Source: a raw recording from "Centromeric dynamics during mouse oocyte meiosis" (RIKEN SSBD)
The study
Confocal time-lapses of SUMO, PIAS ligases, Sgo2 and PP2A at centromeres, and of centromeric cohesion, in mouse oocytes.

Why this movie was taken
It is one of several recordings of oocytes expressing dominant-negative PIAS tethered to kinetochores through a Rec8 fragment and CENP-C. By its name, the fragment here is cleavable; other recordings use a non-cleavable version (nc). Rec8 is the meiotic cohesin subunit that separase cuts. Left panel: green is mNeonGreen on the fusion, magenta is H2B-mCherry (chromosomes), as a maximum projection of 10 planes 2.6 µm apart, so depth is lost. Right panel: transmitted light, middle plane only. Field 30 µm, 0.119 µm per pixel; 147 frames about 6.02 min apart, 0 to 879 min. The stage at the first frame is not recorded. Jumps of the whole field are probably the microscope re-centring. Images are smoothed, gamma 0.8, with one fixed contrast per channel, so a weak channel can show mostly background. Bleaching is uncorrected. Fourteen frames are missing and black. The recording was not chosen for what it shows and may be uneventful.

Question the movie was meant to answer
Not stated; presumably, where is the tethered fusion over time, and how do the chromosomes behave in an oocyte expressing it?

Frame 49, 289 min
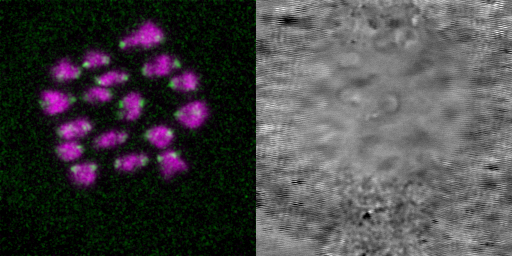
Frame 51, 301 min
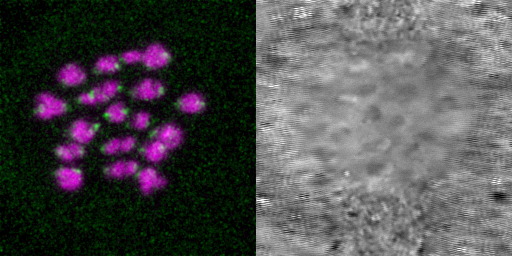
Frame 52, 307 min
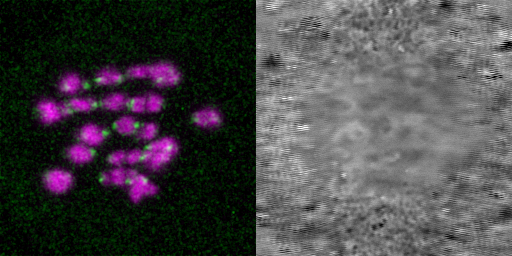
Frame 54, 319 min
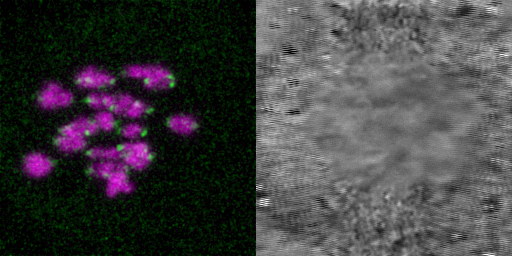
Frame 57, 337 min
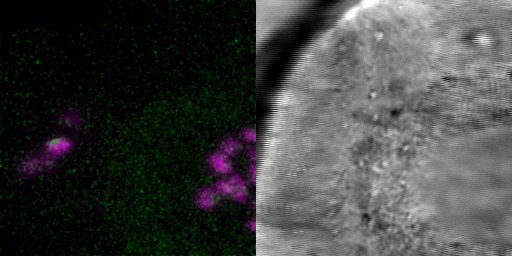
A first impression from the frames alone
Homologues probably separate without a metaphase plate, soon after the bivalents first line up. Seen: bivalents form parallel rows only at about 301-307 min. At 319-325 min the cluster is still about 20 µm long, with outlying bodies toward both ends. By 331 min (earlier note) about 35-40 bodies span about 27 µm, most with fusion foci on the poleward side. Known: mouse oocytes normally hold a plate for a long time before anaphase I, though their checkpoint tolerates a few misaligned bivalents. Inference: anaphase began about 5 h after breakdown with almost no metaphase. The APC/C clock may be uncoupled from alignment, the checkpoint may be weakened by the kinetochore-tethered fusion, or arm cohesin may have failed under the first bipolar tension without separase.

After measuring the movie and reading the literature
Early first division from a loose-looking chromosome array
In this one mouse egg cell the paired chromosomes separated about an hour earlier than in any of five sister recordings and never looked like a tight plate beforehand, but they had shared a common direction for about an hour and a half, and a plate seen at an angle could also look loose.

What cannot be settled comes first. This is a maximum projection of one oocyte, without spindle, checkpoint or separase marker and without a construct-free control. Whether a true metaphase plate existed, and why division came when it did, are untested.

The division itself is real. Between 325 and 331 min the array lengthens from 19.8 to 26.1 µm, counted bodies rise from 20-29 to 37, and about half the H2B signal remains in view by 349 min.

It is early. Anaphase comes 5.1 h after nuclear breakdown, the shortest of six oocytes; three siblings with this construct and two with the non-cleavable one take 6.25-7.2 h.

The claim that bivalents first lined up at 301-307 min is wrong. The axes joining their fusion foci are disordered until about 187 min and mostly parallel, near the later division axis, from 235 min. Shared orientation therefore precedes separation by about 96 min.

Gathering at the equator is late or hidden. The array never becomes compact in projection, whereas four siblings do so 2.4-4.3 h before anaphase. Its spread along the division axis is the largest of six (4.8 µm SD against 2.65-3.7), and two bodies on the left and one on the right stay apart through 307-325 min.

Several measurements weaken a reading of true misalignment. Two siblings, L37 and mut_L3, reach similar length-to-width ratios in single late frames. Removing the outliers makes the core look plate-like, but the same trimming does so in every movie, and this one stays the least plate-like. A simulated complete plate tilted by 60-90 degrees gives the observed ratio in 15-26% of draws, and the set left in view after division is briefly a near-round rosette. Against extreme tilt, isolated bivalents are not shortened as in tilted L55. The projection could thus have produced the looseness, though not the early timing.

I give about 50% to an oocyte at the early end of normal variation that divided from a loose, partly tilted array with about three bivalents displaced, and 35% to a complete tilted plate. Anaphase with off-plate chromosomes has been filmed (PMC5797964), and the checkpoint's tolerance of a few is stated in PMC3898714. An effect of the fusion is unlikely on these counts. Failure of arm cohesin at first tension does not fit 96 min of prior orientation followed by separation within one six-minute interval.

The source paper was not found. 3D stacks with securin or Mad2 imaging in more oocytes would decide.

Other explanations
1. A complete plate, strongly tilted in the projection; only the timing is then unusual. For: simulated 20-body plates give a ratio of 1.13 or more in 15%, 23% and 26% of draws at 60, 75 and 90 degrees tilt, against 0.2-6.5% at 0-45; the set left in view is a near-round rosette at f59-61 (axis ratio 0.85-0.93), although 0.70-0.78 by f64-67 and with wide variation in siblings (L28 0.59-0.68, L37 0.54-0.86, L55 0.27-0.91); tilted L55 also looks compact only at the end. Against: isolated bodies are 3.2 µm long, like edge-on siblings and longer than in tilted L55 (2.75-2.87), so not strongly foreshortened; the same bodies stay apart over f52-55; the spread along the axis is the largest of six. My earlier statement that a round plate cannot look longer along its axis holds only for an evenly filled plate. About 35%.
2. Checkpoint weakened, or APC/C clock advanced, by the tethered dominant-negative PIAS. For: earliest onset with misalignment, the combination seen when Mad2 is reduced (PMC2082075 shows the acceleration). Against: 3 of 3 opened siblings with this construct and 2 of 2 with the non-cleavable one divide at 6.25-7.2 h; no construct-free control. About 5%.
3. Arm cohesin failing at first tension without separase. Against: about 96 min of shared axis first; body count nearly doubles within one 6-min interval, followed by compact sets as in siblings. Separase itself untested. About 2%.
4. Splicing or damaged frames. Against: the array is followed through f51-56, and black frames 46, 48, 50 miss the event. About 1%. Remainder: mixtures, or slow congression from spindle shape.

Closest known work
Nearest: PMC5797964 (opened, passages). In mouse oocytes overexpressing HSET, 40% had chromosomes off the plate before anaphase I, never seen in their controls, and divided with only modest delay. Same: anaphase with outliers. Differs: motor overexpression, delayed rather than early.
PMC3898714 (opened, passages): states that meiosis I is unaffected by rare misaligned bivalents and that the checkpoint response to a few is weak. Differs: Rec8-TEV and Mlh1 oocytes.
PMC2082075 (opened, passages): Mad2 heterozygotes extrude the polar body 33 min earlier (497 against 530 min) and missegregate. Differs: checkpoint gene dose; times are polar body extrusion in another strain.
PMC3220673 (opened, passages): critical-mass idea, and one bivalent holding the checkpoint in a half-oocyte. Differs: bisected oocytes.
PMC5342138 (abstract only): Spc24 depletion gives misalignment and faster meiosis I.
PMC5222697 (abstract only): PIAS/GEI-17 and congression in C. elegans oocytes.
Left as new: only one early, loosely aligned division in an oocyte carrying this fusion, with no demonstrated link to it.

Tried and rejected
Removing the three outliers as proof of a core plate: rejected after the same trimming in all six movies. The along/across ratio as unique to this movie: rejected, L37 and mut_L3 reach it in single frames. 'A round plate cannot look longer along its axis': withdrawn for 20 bodies. mut_L11 as a sibling dividing with an off-plate bivalent: withdrawn. Focus-pair distance as a tilt measure: the shortest-pair rule picks neighbours in crowded arrays. Dimness of one set at f57 as tilt evidence: edge-on mut_L11 shows it too. Largest connected component as the core: it splits the array. MII dyad count for missegregation: not possible in projection.

